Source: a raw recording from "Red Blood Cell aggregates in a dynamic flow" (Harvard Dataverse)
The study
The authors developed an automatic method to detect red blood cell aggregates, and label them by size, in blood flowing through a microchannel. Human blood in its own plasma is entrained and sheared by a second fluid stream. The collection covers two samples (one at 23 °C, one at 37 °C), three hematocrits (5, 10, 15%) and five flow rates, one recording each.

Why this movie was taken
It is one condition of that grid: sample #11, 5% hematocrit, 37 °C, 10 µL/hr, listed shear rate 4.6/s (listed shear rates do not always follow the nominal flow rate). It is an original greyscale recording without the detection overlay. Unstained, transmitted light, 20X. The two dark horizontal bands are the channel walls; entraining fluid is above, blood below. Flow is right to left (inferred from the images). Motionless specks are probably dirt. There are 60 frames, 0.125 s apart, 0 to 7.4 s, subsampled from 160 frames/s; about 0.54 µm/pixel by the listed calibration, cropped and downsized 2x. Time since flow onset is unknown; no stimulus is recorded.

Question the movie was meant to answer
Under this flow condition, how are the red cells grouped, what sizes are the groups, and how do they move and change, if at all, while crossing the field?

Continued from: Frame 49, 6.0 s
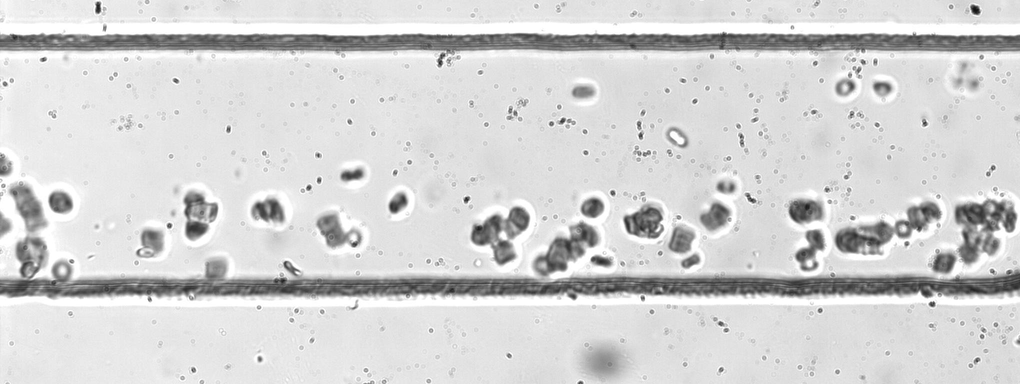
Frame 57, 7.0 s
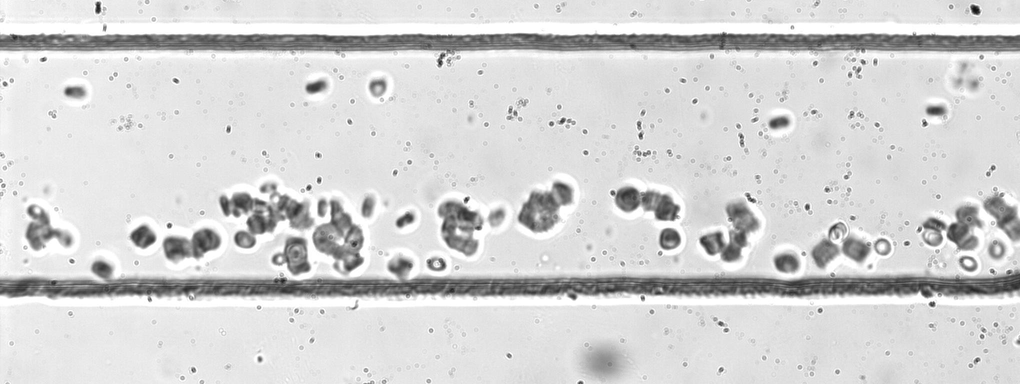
Quickening flow is now both splitting red-cell groups and crowding them together, so speeding up does not simply favour breakup, as my last note implied. Flow is still accelerating across the channel: a stray near the entraining wall goes from about 250 to 305 µm/s.

One wall-side aggregate shows the gradient pulling it apart. At first it has one continuous outline, then it opens into three pieces moving at about 185, 140 and 85 µm/s, slowest beside the wall. The middle piece stays a compact upright banded stack, so junctions again yield first.

Just upstream, a large pile moving at about 265-290 µm/s catches a banded rod ahead, then overruns the slower pieces, giving a crowd nearly 80 µm long. The wall-side piece reappears behind it still slow, so it was covered, not captured; the upright stack's contact is also unproven.

Farther upstream, a bent chain folds into a compact aggregate and stays together at over 260 µm/s, supporting real bonds.

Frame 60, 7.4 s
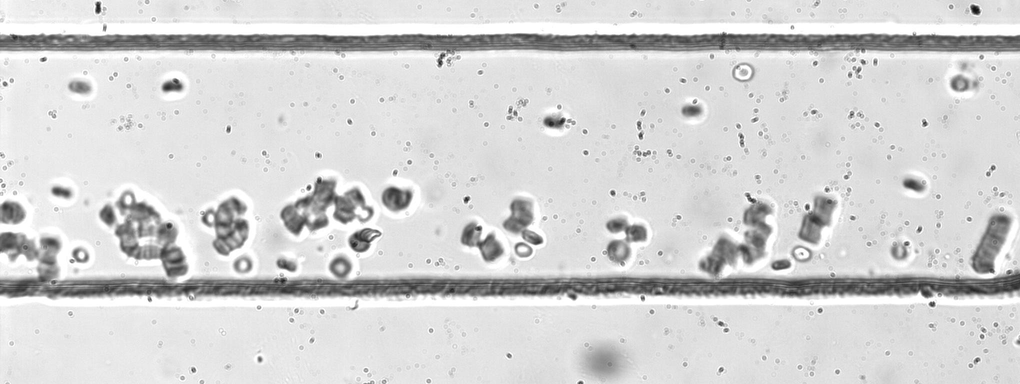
The quickening flow has levelled off, but red-cell groups still exchange partners, so turnover does not need acceleration. Four strays in the entraining stream hold steady speeds of about 290-345 µm/s.

The large pile near the exit moves at about 260 µm/s and sweeps past the upright wall-side stack, which keeps to about 165 and now trails at its rear with bands intact. That contact held neither back, so it was probably overlap or sliding. The compact aggregate behind likewise covers and then clears a near-wall cell moving at about 80.

Farther upstream, a chain at about 390 µm/s catches a group at about 345 and closes into one outline, a possible merger; a round cell behind it was probably shed from the chain's rear. A sharply outlined cell crosses several groups at about 665 µm/s without slowing, clearly in another layer.

An intact banded rouleau enters as the recording ends: short stacks endure, while larger assemblies remain transient.

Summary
Human red cells in plasma adhere face to face into short stacks (rouleaux), which join through weaker contacts into clusters and chains. Cells beside the blood-side wall move slowest, so faster groups overtake slower ones: the same velocity gradient brings groups together and pulls them apart. Large branched chains were already present at 0 s. The long chain parted from its front cluster at 0.5 s, then shed and gained members until it left (by 2.5 s). From about 1.0 s the flow slackened in every layer, mid-channel cells falling from about 240 to 105 µm/s by 2.1 s. An isolated rouleau split between 2.5 and 2.9 s, and the large diagonal cluster loosened, held, then lost a lobe by 4.0 s. Flow quickened from about 3.4 s. A crowd about 110 µm long formed by 5.0 s and opened within half a second. By 7.4 s speeds had levelled off near 330 µm/s, yet partner exchange continued. Most breaks fell at junctions between stacks, while many banded stacks travelled, turned and tumbled intact.

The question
The movie answers this partly. Red cells occur as singles, doublets, short banded stacks and branched assemblies tens of micrometres long; the longest outlines reach about 130-140 µm (0.3, 0.8 s). Connected outlines average roughly 260-360 µm², within the 159-586 µm² reported for high-plasma-viscosity samples such as #11 (PMC6053157). Groups drift downstream, rotate, fold, collide and shed members while crossing. Breakup is clearest at 0.5, 2.9, 4.0 and 5.4 s. Joining is less certain, because touching outlines can be cells at different depths, as at 2.1 and 3.3 s. Exact cell counts per group, and any steady size distribution, cannot be read: discs hide one another, crossings last under a second, flow speed varies, and only one recording was made.

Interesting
1. Stacks outlast junctions. Larger contact area is the obvious cause, but in plasma the force separating two cells rises as their contact area shrinks (PMC9763627), so junctions may instead be younger, or take more load. Fairly sure of the pattern, not of the cause, since some stacks bent or opened. Test: measure contact lifetimes by contact type and age in known shear, varying fibrinogen.

2. Flow was unsteady at a nominally constant rate. The visible gradient across the blood layer ranged from about 1 to 5/s, so 4.6/s is a label rather than a constant. Recordings at 5 and 7.5 µL/hr also swing at least twofold, and syringe pumps are known to be unsteady at low rates (PMC7231304). Meanwhile the blood layer's edge drew about 18 µm toward its wall and cell-covered area fell about 40%, while single cells returned to the entraining stream, which is saline in this system (PMC6053157). The blood feed probably weakened relative to that stream; diluting the plasma could also weaken adhesion. Confident of the changes if frames are evenly spaced, less of the cause. Test: track tracer beads and dye the plasma, with pressure logged.

3. Depth matters. Sharply outlined cells crossed groups without slowing, as a 60 µm deep channel allows (PMC6053157), and half-turns under 0.4 s suggest local shear above 4.6/s. Very sure of the crossings, moderately of the shear estimate. Test: depth-resolved bead velocimetry and confocal imaging.

